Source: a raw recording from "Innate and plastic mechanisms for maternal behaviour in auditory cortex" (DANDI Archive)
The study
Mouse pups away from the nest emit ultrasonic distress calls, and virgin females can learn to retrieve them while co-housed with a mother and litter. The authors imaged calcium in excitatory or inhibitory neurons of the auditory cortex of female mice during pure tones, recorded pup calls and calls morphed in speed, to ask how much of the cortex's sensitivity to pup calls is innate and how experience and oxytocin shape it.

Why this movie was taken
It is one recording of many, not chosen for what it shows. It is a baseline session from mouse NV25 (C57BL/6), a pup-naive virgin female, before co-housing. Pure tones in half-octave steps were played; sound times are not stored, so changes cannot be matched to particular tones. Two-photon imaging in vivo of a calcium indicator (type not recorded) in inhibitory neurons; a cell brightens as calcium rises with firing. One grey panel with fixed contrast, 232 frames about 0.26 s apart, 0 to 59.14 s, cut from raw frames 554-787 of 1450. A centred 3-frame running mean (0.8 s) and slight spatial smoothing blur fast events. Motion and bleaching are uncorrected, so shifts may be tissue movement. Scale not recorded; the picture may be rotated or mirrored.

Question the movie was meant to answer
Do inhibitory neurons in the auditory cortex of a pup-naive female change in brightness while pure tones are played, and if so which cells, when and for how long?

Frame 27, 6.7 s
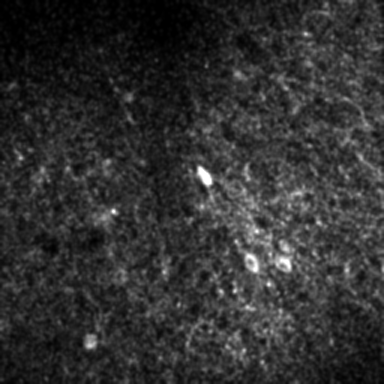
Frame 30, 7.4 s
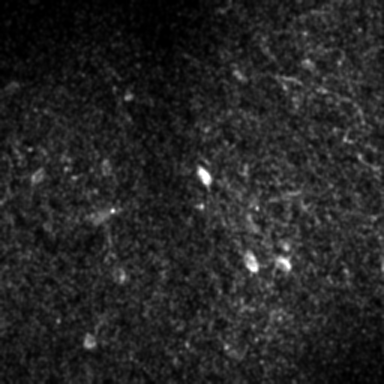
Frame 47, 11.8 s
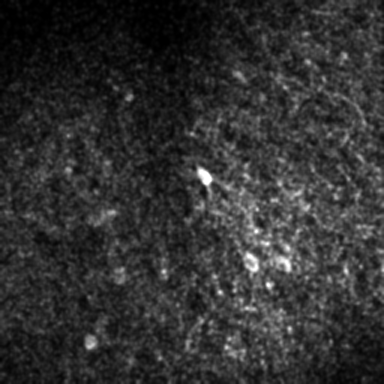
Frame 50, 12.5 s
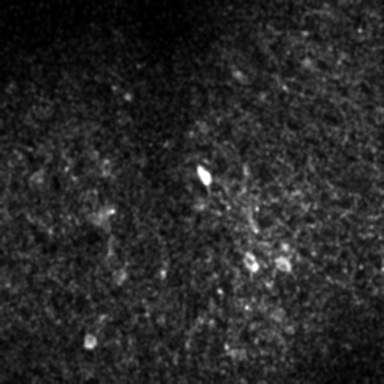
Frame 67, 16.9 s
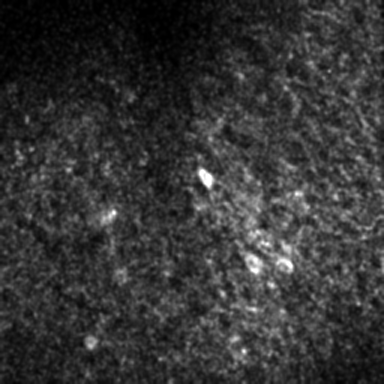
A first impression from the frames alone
Spindle neuron and neurites follow a hidden clock of about 5.1 s, with strong, weak and missing steps. Seen: the spindle soma fills to the display ceiling near 6.7, 11.8, 16.9, 42.2 and 52.7 s and rises weakly near 33 and 58 s. Shared neurite brightening occurs on these steps and also near 27 s. The steps near 22 and 37 s have no clear shared episode. Spindle response and neurite surge seem graded together: both are strong on the same five steps, and both are weaker near 27, 32 and 58 s. Established: auditory cortical interneurons can differ in drive between tone frequencies, and a fixed schedule with varied tones would give regular timing with irregular amplitude. Inference: the pattern may carry frequency tuning even without the sound log. Adaptation after the first three strong steps, or changing arousal, is an alternative.

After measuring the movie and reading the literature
A hidden nine-step sound list explains the rhythm
Surges of light in this mouse's auditory cortex keep to a 5.12-second schedule shared with two other mice, and in two of the three mice their strong and weak steps clearly repeat every nine steps, which is best explained as ordinary responses to a fixed, repeating list of tones.

No sound log or silent recording is available, so the link to sound is inferred. The question was whether a spindle-shaped inhibitory neuron and nearby neurites follow a hidden clock, and whether uneven steps reflect tones.

The clock is real. After motion correction, 7 of 8 large field surges and 7 of 8 spindle peaks fall at one phase of a 20-raw-frame (5.12 s) grid; coherence is 0.69, whereas noise averaged the same way never exceeds 0.25. Off-clock surges exist too, notably at 46.6 s. The spindle cell rises 78-99% on the five named steps and 47-52% at 33 and 58 s.

The description errs on grading. The field surge at 32 s equals that at 6.7 s, though the spindle's response is about half; at 42 s the reverse holds. Still, raw spindle and field amplitudes correlate at 0.91 over twelve steps, falling to 0.28 among strong steps after neuropil subtraction. Clipping limits either conclusion.

Other movies decide the timing. In 5 of 5 pure-tone recordings, from three mice, surges start at the same phase although the clips start at different ones (p=0.00001). The one pup-call recording lacks it. An internal rhythm would not stay locked to acquisition start in different animals.

Amplitudes also have an order. They repeat every nine steps within recordings (familywise p=0.019) and across recordings (0.65 over 125 pairs, identical steps excluded, familywise p=0.0005). Other recordings predict the held-out one in 4 of 5 cases. The exception is NV106 (r=0.46, p=0.075), so the cycle is shown in two mice and only compatible with the third. The simplest reading is nine half-octave tones in a fixed loop; which step is which frequency is unknown.

This favours the reader's idea that step size follows tone identity, for the field as a whole. Adaptation or arousal would not make a nine-step pattern shared by NV25 and NV28, though either may add variance. For the spindle cell itself, only three positions recur: two agree and one falls from 0.88 to 0.52. Its tuning is plausible but untested. Motion does not explain its trace (r=-0.15, 0.06).

Biologically this is expected. Auditory cortical interneurons respond to limited ranges of tones (PMC4460767), and neuropil carries tone signals (PMC7269667). The source paper could not be opened, so its Methods may state this sequence. What remains is practical: missing tone times can probably be rebuilt from frame number. Unclipped traces over all 1450 frames would settle the single-cell question.

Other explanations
1. Adaptation after the first three strong steps as the main cause: about 3%. Against: strong field steps recur at 32, 53 and 58 s; amplitude against order r=-0.10, against previous amplitude r=-0.12. For: spindle 0.88 then 0.52 at one repeated position.
2. Arousal or movement sets step amplitudes: about 4% as the main cause; it would not repeat at lag 9 in NV25 and NV28. It is likely to add to off-clock surges and trial variance. No behaviour record, so untested.
3. Intrinsic 5 s rhythm: about 1%. It would not hold one phase from acquisition start in three mice, or be absent in the pup-call movie (R 0.15, p=0.52).
4. Acquisition artefact every 20 frames: about 2%. Amplitudes run from zero to 1.2 and the bottom-left cell darkens on 6 of 7 strong steps.
5. Motion or focus: under 2%. Spindle against shifts r=-0.15 and 0.06.
6. Running mean, excerpting or display scale: under 1% for the clock. Noise averaged the same way reaches R=0.25 at most, against 0.69; clip starts differ in phase. But clipping does compress the strong spindle peaks, and blur may move onsets by about one frame.
7. Spindle response is only neuropil bleed: about 3%. It is strong at 42 s when the field is modest, and still responds after local subtraction.

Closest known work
Nearest: PMC4460767 (opened, passages): VIP and PV interneurons in mouse A1 respond robustly to pure tones, with bandwidths of about 1.2 and 1.4 octaves against 0.8 in pyramidal cells. Same: tone-driven interneurons with limited frequency range. Differs: loose patch, anaesthesia, known tones and cell class. What is left as new here is only the recovery of this dataset's unlogged sound schedule and cycle, not a biological principle.
PMC7269667 (opened, passages): in two-photon auditory cortex imaging, neuropil contamination can change a neuron's apparent best frequency. Same: neuropil carries tone signal. Differs: known stimuli, not inhibitory-specific.
PMC8387235 (opened, passages): maternal-behaviour study with pseudo-random tones at 0.5-1 Hz for locating cortex. Differs: photometry and units, another protocol.
PMC6751373 and PMC10216262 (not opened; search abstracts): movement and arousal modulate auditory cortical VIP/SOM activity; relevant to rival 2.
No paper recovering this dataset's tone order was found in one search.

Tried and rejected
Rayleigh test on all local maxima was weaker: p=0.015 in main and 0.34 in rec_15980809, because small off-clock peaks count equally. Counting only peaks above 0.3 gives on-clock 7/8, 8/10, 7/8, 6/7 and 6/12 (NV106), by recording main, 773, 809, 817, 671, against 0/3 for pup calls. Peak-minus-baseline amplitudes were contaminated by off-clock surges (trial 37 = -0.28) and replaced by summed rises. Matching identical step numbers across recordings gave r=0.73 (n=8) and 0.63 (n=9), but lags of -4 gave 0.54 and 0.84 with n=4-5, so that test alone was not trusted. Response maps of strong steps are all alike (r 0.61-0.86), so maps do not identify tones. Periods 13 and 14 also give positive values (0.18-0.40) and 18 gives 0.70 as the double of 9. Neuropil subtraction creates false dips in the bright pair.

